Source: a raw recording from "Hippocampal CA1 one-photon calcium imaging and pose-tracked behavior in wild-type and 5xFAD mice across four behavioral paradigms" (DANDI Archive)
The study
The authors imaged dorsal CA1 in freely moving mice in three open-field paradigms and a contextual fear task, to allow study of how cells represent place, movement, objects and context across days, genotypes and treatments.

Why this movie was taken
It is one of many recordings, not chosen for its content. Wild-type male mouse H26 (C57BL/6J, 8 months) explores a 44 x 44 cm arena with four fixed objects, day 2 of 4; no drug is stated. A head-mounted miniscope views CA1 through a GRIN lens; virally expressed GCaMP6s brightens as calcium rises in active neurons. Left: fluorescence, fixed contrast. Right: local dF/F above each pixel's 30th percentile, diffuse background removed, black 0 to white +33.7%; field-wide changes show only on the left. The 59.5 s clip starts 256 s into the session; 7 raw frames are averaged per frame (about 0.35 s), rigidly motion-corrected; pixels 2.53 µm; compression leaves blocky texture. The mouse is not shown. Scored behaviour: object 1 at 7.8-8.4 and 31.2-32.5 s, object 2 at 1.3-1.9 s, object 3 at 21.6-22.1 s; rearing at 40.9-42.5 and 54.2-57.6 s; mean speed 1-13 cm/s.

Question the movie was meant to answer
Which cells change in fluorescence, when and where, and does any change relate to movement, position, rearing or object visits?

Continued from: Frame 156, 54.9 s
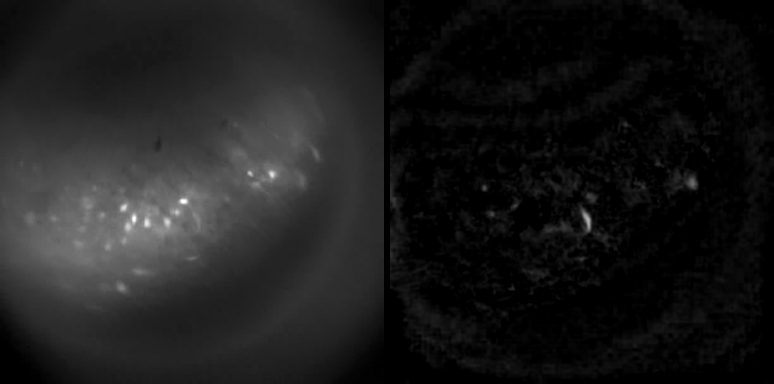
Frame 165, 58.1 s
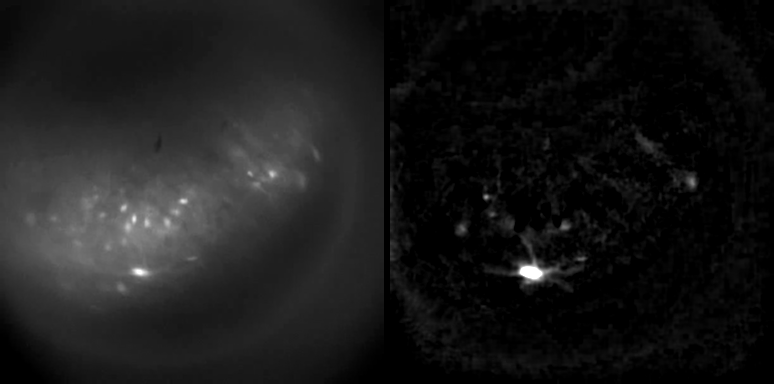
One lower CA1 neuron fires a strong burst at the very end of the second rear (54.2-57.6 s) and stays intense after it. A neighbour about 15 µm away brightens first, at 57.0 s. The lower neuron itself is at the display ceiling by 57.4 s and peaks in raw fluorescence at 57.7 s, when calcium already fills processes spreading sideways and one rising toward the central cluster, probably because spiking invades the dendrites.

Its position, within a few micrometres, and its shape match the neuron with radiating processes that fired late in the first rear, so it is very probably the same cell. The first rear was at the wall and this one in the centre zone, which makes a single place field less likely and the cell the clip's best rearing or descent candidate. However, it also rose weakly at 15.6 s with no rear, and the dendrite shape still leaves interneuron identity open.

Earlier in the rear, a central soma brightens abruptly at 55.3 s beside the curved process, holds to about 56.7 s, then declines. The process fades from 56.0 s and is gone by 58.1 s; their link is unclear. Constantly bright cells lose about 30% of their raw contrast by 57.4 s, so focus shifts during this rear, but the lower neuron more than doubles in raw fluorescence against that trend.

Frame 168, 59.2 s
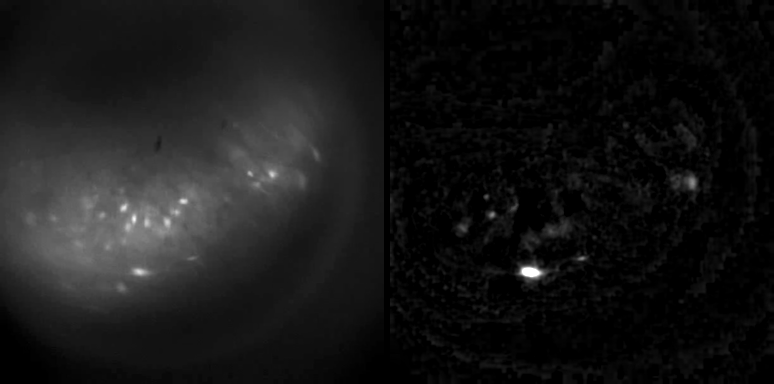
The lower CA1 neuron probably stops bursting soon after the second rear (ended 57.6 s), as its dendrites clear calcium ahead of its soma. The branches on either side weaken by 58.5 s and the process rising toward the central cluster thins, until almost all are gone at 59.2 s. The soma stays at the dF/F display ceiling, but its raw fluorescence falls steadily. Dendrites fading first around a saturated soma repeats the pattern after the first rear.

The small body along its sideways process stays raised as the process fades. It was already raised before this burst began and has its own raw signal, so it is very probably a neighbouring soma rather than part of that dendrite.

Diffuse dF/F patches spread below the cluster at 58.8-59.2 s while raw glow there stays almost level, so they probably reflect defocused cells or processes rather than a surge in neuropil. Constantly bright cells are only starting to regain contrast. Two small somata at the cluster's far side trade strength, while the lens-margin neuron stays raised through rear and descent, arguing against posture alone driving it.

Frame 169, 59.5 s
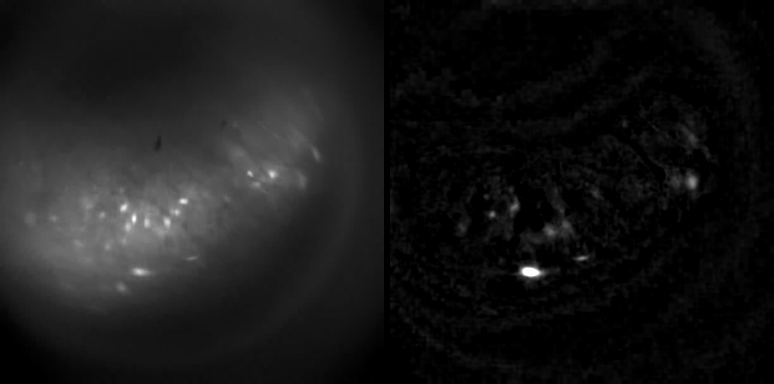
CA1 changes little in the last third of a second: the lower neuron is still clearing calcium after its burst, and only weak activity appears elsewhere. Its soma stays at the display ceiling with short stubs at either end, while the link to the small body beside it is gone. That body persists, further supporting a separate soma. The diffuse patches below the central cluster resolve into two faint, compact spots, perhaps somata starting to fire. Constantly bright cells regain raw contrast in this step and glow rises across the whole field, so returning focus and changing light could contribute. The lens-margin neuron remains raised.

Over the clip, small, changing groups of neurons fire in turn, as place-related coding could produce. The lower neuron, active late in both rears, is the best behavioural candidate, though it also rose weakly once without a rear. Object links stay unresolved because several cells fire before contact, and without the mouse's path, place cannot be fully separated from posture, objects or speed.

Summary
Dorsal CA1 neurons fire sparsely and in turn. Spike bursts admit calcium, GCaMP6s brightens, and the signal decays over a second or more, usually sooner in thin processes than in somata. At 0.0 s about ten somata were raised. Activity then moved among the central cluster, lower cells and isolated cells, with central cells rising around the object 1 visits (7.8-8.4 and 31.2-32.5 s), partly before contact. At 24.1 s two neurons fired nearly together; one stayed intense to about 27 s, while the other paused and fired again at 26.6 s. The broadest co-activation built from 40.0 s, just before the first rear, and lasted through it as new cells joined; at least three of its first cells fired again at 42.9-43.6 s. Activity was weak by 48.5 s, then overlapping bursts resumed. A lower neuron fired at the end of the second rear, from about 57.4 s, and remained bright at 59.5 s. Much of the raw glow change is field-wide, extends beyond the cells, and probably reflects light or optics. The cell turns probably reflect changing place, movement or shared input.

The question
Partly answered. The movie shows clearly which cells change and when: for example, the pair at 24.1 s, an isolated cell still bright at 39.3 s, few raised cells at 48.5 s and the lower neuron at 59.5 s. Rearing has the best candidate: the lower neuron, very probably the same cell, saturated by 41.8 s and by 57.4 s, each within a second of a rear's end. The first rear was at the wall and the second in the centre zone, which makes one place field less likely. Against this, it rose weakly at 15.6 s without a rear, and in one clip from the next day, with the same field of view, it stayed dark through the only rear. The link is suggestive, not proof. Object links are unresolved: several cells rose before contact (6.7, 19.8, 30.1 s), strong firing occurred without scored events (24.1 s), and central cells active at both object 1 visits also rose near 16, 20 or 39 s. Speed is known only as 2 s means: the number of active cells rose weakly with it (rank correlation 0.35, about 7% of time-shifted comparisons as strong), and no single cell tracked it beyond chance. The mouse's path is not shown, so place fields cannot be tested.

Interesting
1. The lower neuron's processes run across the axis shared by most others (41.8, 57.7 s; stubs at 59.5 s), with one rising toward the cluster. It could be a horizontal interneuron, since those in stratum oriens spread dendrites within one plane (PMC6428725), or a pyramidal cell with visible basal and apical dendrites. Confidence in identity is low. Interneuron-specific labelling or post hoc histology would test it.

2. Neurons that start together can stop separately. The pair at 24.1 s shared an onset, but one sustained its signal and the other fired two bursts. Shared input with different excitability, inhibition or place fields could explain this. The timing is clear; the cause is a guess. Aligning many such pairs to position, with simultaneous electrophysiology, would help.

3. Three or more neurons fired together at 40.0-40.7 s, before the first rear, and together again at 42.9-43.6 s, as it ended; nothing similar came with the second rear. Steady contrast in constantly bright cells makes a focus shift unlikely at the first rear, whereas focus did shift during the second. Shared input or overlapping place fields by the wall could explain the repeat. A sharp-wave ripple is possible, but synchronous CA1 ensembles also form during exploration without ripples (PMC12517686). Field-potential recording, accelerometry and tracked position would separate these.

